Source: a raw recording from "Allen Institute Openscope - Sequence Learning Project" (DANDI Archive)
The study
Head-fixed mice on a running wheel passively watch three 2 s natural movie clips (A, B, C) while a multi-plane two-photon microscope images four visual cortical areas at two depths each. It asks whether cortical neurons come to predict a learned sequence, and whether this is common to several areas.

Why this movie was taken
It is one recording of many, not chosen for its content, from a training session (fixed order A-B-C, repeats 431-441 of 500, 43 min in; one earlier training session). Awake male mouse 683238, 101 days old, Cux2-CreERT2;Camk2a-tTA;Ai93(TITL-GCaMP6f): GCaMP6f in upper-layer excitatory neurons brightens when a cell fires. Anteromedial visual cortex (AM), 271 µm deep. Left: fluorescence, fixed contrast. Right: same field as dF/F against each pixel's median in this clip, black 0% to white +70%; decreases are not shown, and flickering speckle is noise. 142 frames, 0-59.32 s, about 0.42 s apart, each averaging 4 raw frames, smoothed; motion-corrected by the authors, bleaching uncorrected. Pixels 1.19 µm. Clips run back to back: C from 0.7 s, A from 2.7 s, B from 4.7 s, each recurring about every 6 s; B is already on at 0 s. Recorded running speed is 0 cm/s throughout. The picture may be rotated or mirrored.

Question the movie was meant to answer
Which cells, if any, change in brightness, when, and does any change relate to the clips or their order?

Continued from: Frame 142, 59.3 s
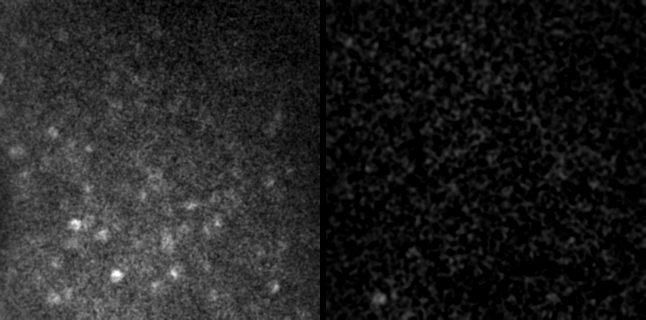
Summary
In this AM plane, spiking in upper-layer excitatory neurons lets calcium in through voltage-gated channels, and GCaMP6f reports the bursts. The network fired sparsely: a few somata at a time brightened, usually for 0.4-2 s, while most stayed near baseline.

Two neighbours were active at 0 s and again in B at 11.8-12.6 s. Other strong bursts came in late A (4.2, 10.5, 22.3, 28.6, 40.4, 46.3, 52.2 s), around the start of B (17.2, 40.8 s), later in B (41.7-42.1 s) and early in C (13.5, 19.4, 31.1, 43.3 s). Many came from the same few cells returning. Strong firing was rarest around the C-to-A switch, with near-silence at 8.4, 14.7-15.6, 21.0, 33.2, 38.7, 45.0-45.9 and 56.0 s. The last A-to-B switch, near 58.8 s, passed almost without firing. The mouse was stationary, so running cannot explain these changes.

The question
The movie answers this partly. It shows which cells change and when, and a few of them are tied to the clips, although they often fail to respond. One cell near the field's edge fired strongly in five of ten A clips (4.2, 22.3, 40.4, 46.3, 52.2 s) and weakly in a sixth, always starting about 1.2-1.6 s into A. A flank cell fired in three of ten C clips, each time 0.6-0.7 s after onset. Shuffling time within each cycle rarely produces such regularity, even allowing for the number of cells tested. Most other cells recur too rarely to judge. Whole-field fluorescence also rose by a few percent 0.6-1.0 s into every fully recorded B. It rose nearly as much in the dimmest areas, so stray screen light may explain it as well as neuropil.

Order is not resolved. Because A is always followed by B, late-A firing may reflect A's content or anticipation of B. In V1, responses to repeated natural movies are likewise sparse, with precise timing but variable strength (PMC8397750).

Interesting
1. The near-edge cell's late-A burst could be a response to a late feature of A or an anticipation of B. Confidence is high in its timing, low in its meaning. In another recording of this plane two days later, with clips in random order, it fired weakly late in one A and strongly once as a B began after grey, which settles neither. Many A-then-B and A-then-other trials would separate them.

2. The early-C flank cell probably responds to C's content. In that random-order recording the cell at the matching position fired in three of five C clips, after A or B, and in no other clip or grey, so it does not need the learned order. Confidence is fairly high. Averaging all repeats would give its response probability.

3. The two well-separated cells strong at 17.2 s were active together again in B at 41.7-42.1 s, but one had begun earlier, at 40.8 s, and the other fired without it at 49.2 s. They may share input or coincide by chance; confidence in a link is low. Correlation across all repeats would test it.

4. The intense cell at 42.1 s lit thin processes that faded before its soma. Back-propagating spikes with faster dendritic calcium clearance could explain this. Confidence is moderate, as dimmer processes may simply reach noise first. Faster, higher-magnification imaging with a calcium-insensitive dye would help.

5. The brightest resting soma stays within about 10% of its baseline throughout, while the next brightest rises by about a quarter at 5.0 and 40.0 s. Bright rest may reflect much GCaMP6f, high resting calcium or tonic firing, and does not exclude bursts. Targeted cell-attached recording would separate these.

